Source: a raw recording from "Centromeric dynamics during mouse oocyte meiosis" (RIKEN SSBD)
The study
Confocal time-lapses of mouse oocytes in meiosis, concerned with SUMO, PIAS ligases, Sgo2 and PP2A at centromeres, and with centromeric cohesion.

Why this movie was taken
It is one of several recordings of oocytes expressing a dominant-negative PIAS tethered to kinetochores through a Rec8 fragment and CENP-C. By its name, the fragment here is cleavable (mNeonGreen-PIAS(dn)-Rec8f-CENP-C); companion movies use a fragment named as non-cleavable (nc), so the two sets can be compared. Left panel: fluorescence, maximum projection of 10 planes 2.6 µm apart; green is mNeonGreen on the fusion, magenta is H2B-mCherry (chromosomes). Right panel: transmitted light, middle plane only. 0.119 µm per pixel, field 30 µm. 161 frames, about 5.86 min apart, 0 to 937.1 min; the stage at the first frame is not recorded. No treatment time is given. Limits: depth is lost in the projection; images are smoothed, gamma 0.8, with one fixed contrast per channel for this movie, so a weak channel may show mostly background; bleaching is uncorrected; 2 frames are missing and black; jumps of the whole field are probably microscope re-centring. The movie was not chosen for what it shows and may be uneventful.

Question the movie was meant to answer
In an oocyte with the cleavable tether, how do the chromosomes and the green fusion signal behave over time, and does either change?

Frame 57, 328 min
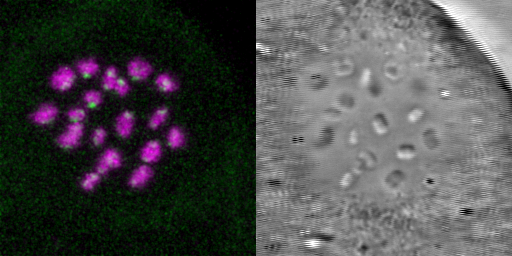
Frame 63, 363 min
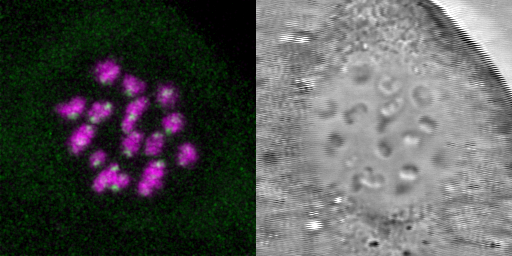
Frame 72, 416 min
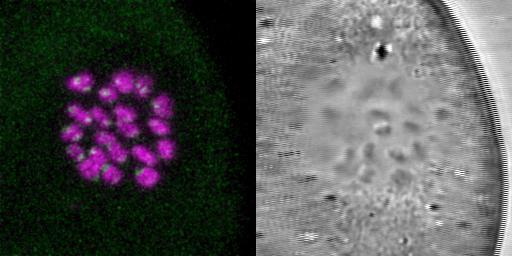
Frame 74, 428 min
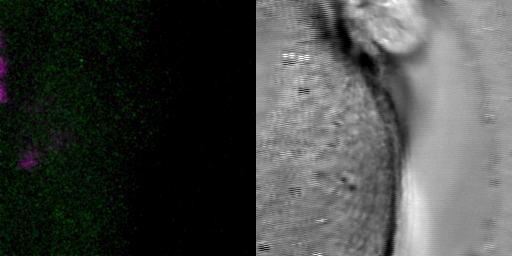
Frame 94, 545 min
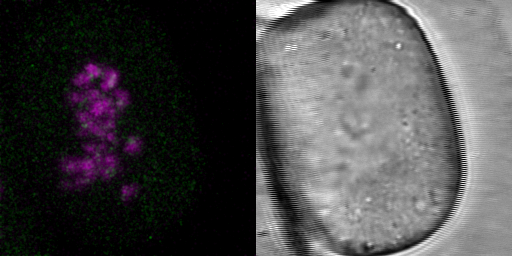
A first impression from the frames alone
The supposedly cleavable fusion does not drop abruptly across anaphase I. Seen: discrete mNeonGreen foci remain on the chromosome set at 451-492 min, with contrast about equal to 416 min according to the notes. Established: separase must have been active for homologues to separate. Inference: the fragment at kinetochores may be poorly cut, perhaps because Sgo2-PP2A at centromeres keeps it dephosphorylated as it does endogenous Rec8; alternatively cleaved fusion is quickly replaced. Protection of an artificial tether at kinetochores would itself report where the protection zone reaches. Frames between 428 and 445 min that could show a brief drop are missing.

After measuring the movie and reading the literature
A "cleavable" kinetochore tag survives the first division
In all three dividing mouse eggs examined, a fluorescent protein attached to chromosomes by a link named as cuttable stayed on when the chromosomes separated, as it did in one egg with a version named as uncuttable, so these movies show no sign that the link was cut but do not say why.

The tests that would show whether the tether is cut (a direct cleavage readout, translation block, separase or Sgo2 loss) cannot be made on these movies. What can be asked is whether green leaves kinetochores at anaphase I. It does not: no halving in 3 of 3 dividing cleavable oocytes, and none in the single non-cleavable oocyte fully measurable.

The oocyte expresses fluorescent, dominant-negative PIAS joined to CENP-C through a Rec8 fragment. The first reader saw foci remain on the polar-body set. That is correct. The ten brightest measure 0.39 at 416 min, 0.29 at 451 min and 0.43 at 492 min, against 0.05-0.07 for background maxima. This one set carries 1.08, then 1.23 times its half-share of green; H2B 0.96 and 1.06. Frames 74-77 are aimed away, not missing.

L43 and L50 close that gap. Green summed over both sets at first separation is not reduced: 383 to 479 and 531 to 688; non-cleavable L25 gives 482 and 332, then 503. Green/H2B after against before is 1.13, 1.19, 1.29 for cleavable and 1.24 for L25. Non-cleavable L20 keeps foci just after anaphase but is then lost.

Several measurements cut the other way. Focus contrast dips after anaphase in all four oocytes, L25 included. L25's followed set is the brighter of two; both summed give 1.12 rather than 1.52. The main movie's late ratio (0.70) is below L25 (1.02), although L50 and L43 are not. With one non-cleavable oocyte, a modest difference is not excluded.

Maximum projection of planes 2.6 µm apart does not give true sums. Separation uncovers overlapped foci and could mask part of a loss; H2B in the same projection argues against a large effect, but losses below about 15-20% would escape.

Green then rises in telophase and falls as chromosomes re-spread, in three cleavable oocytes and in L25. Neither step therefore needs cleavage. The rise is small in the main movie (1.17) and partly optical in L43, where H2B brightens. CENP-C re-loading is a guess from chicken cells.

Why the fusion persists is untested. Sgo2-PP2A protection is possible; against it, centromeric REC8 is reported cut in meiosis I. A poorly cut construct is likelier, since Rec8 sensors need a specific phosphorylation. Rapid replacement and self-retention of PIAS remain open.

The nearest opened paper, PMC12436617, shows an Scc1 sensor that is cut at anaphase I. What is left is a descriptive point about one construct, which the unread source (Ding et al. 2018) may already plot in its Figure 4.

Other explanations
1. Poor cutting because Sgo2-PP2A keeps the fragment dephosphorylated (first reader), about 15%. For: centromeric Rec8 is protected by Sgo2-PP2A in MI. Against: never tested here; centromeric, as opposed to pericentromeric, REC8 is reported cut in MI.
2. Poor cutting for construct reasons (out of cohesin context, unphosphorylated, buried, outnumbering separase), about 40%. For: a mouse Rec8 sensor needs S482 phosphorylation; 3 of 3 cleavable oocytes resemble the one non-cleavable. Against: not tested.
(1+2 = the 55% above.)
3. Cut, but replaced by new fusion within a frame, about 22%. For: cytoplasm stays green; the telophase rise shows that binding can increase; a replaced pool would also look like L25. Against: persistence in the polar body; no integrated dip at 6-min spacing in 3 of 3; CENP-C largely immobile in M phase, though not measured in oocytes.
4. Cut, but mNeonGreen-PIAS stays bound by itself, about 8%. Not excluded.
5. Partial cutting or a cut sub-population too small to see (below about 15-20%), about 8%.
6. Artefact, about 7% for persistence, higher for the size of the telophase rise. See projection: planes 2.6 µm apart, maximum projection, so integrated values are not true sums; separating sets uncovers overlapped foci and raises the integral, which could hide part of a real loss. Discrete foci above the ring and H2B measured in the same projection limit this but do not remove it. In L43, H2B itself rises (twice the set = 1.31-1.43 of before).

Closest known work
Nearest opened: PMC12436617 (opened, passages). An Scc1-based separase sensor on H2B changes colour at anaphase I in mouse oocytes. Same: artificial separase substrate on chromosomes, live, meiosis I. Differs: Scc1, whole chromosome, visibly cut. What is left as new: 3 of 3 oocytes in which a Rec8-fragment/CENP-C tether is not lost at anaphase I; a descriptive, construct-level point that the unread source may already contain.
PMC9656630 (opened, passages): review; Rec8 sensor cleavage in mouse oocytes needs S482, phosphorylated by Aurora B/C. Not a CENP-C tether.
PMC8629431 (opened, passages): centromeric REC8 cut in MI, pericentromeric protected. Endogenous cohesin.
PMC8013787 (opened, passages): background on Sgol2-PP2A protection; no tether found.
PMC8942963 (opened, passages): CENP-C mobile in interphase, immobile in mitosis, chicken cells. A lead for the telophase rise.
PMC4412405 (search abstract only, not opened): GFP::CPAR-1 vanishes exactly at anaphase I by separase in C. elegans; the opposite behaviour.

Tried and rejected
Missing frames as the gap: frames 74-77 exist with chromosomes out of view.
Noise or haze taken for foci: rejected by ring controls.
Drop hidden by halving of the set: rejected by half-share and H2B.
Drop missed only because of the main movie's gap: rejected, L43 and L50 are in view.
Later fall as delayed cleavage: not needed, L25 falls too; not excluded as a contribution in the main movie (0.70 against 1.02).
Long-term decline as cleavage: rejected, green falls before anaphase (0.91 to 0.39, frames 10-72) and in undivided L45; bleaching, dilution or turnover.
Measurements that went the other way: focus-contrast dip in all four measured oocytes; ten-brightest dip at first separation; L25's followed set is the brighter of two (frame 85: 329 against 167; green/H2B 0.18 against 0.14), so its single-set value of 1.52 for twice the set overstates it; the two sets summed are 496 against 443 before, 1.12. The same selection may inflate L43 (263 against 216 at frame 80, the weaker set touching the edge). L50 pre-anaphase values scatter widely (435-658).

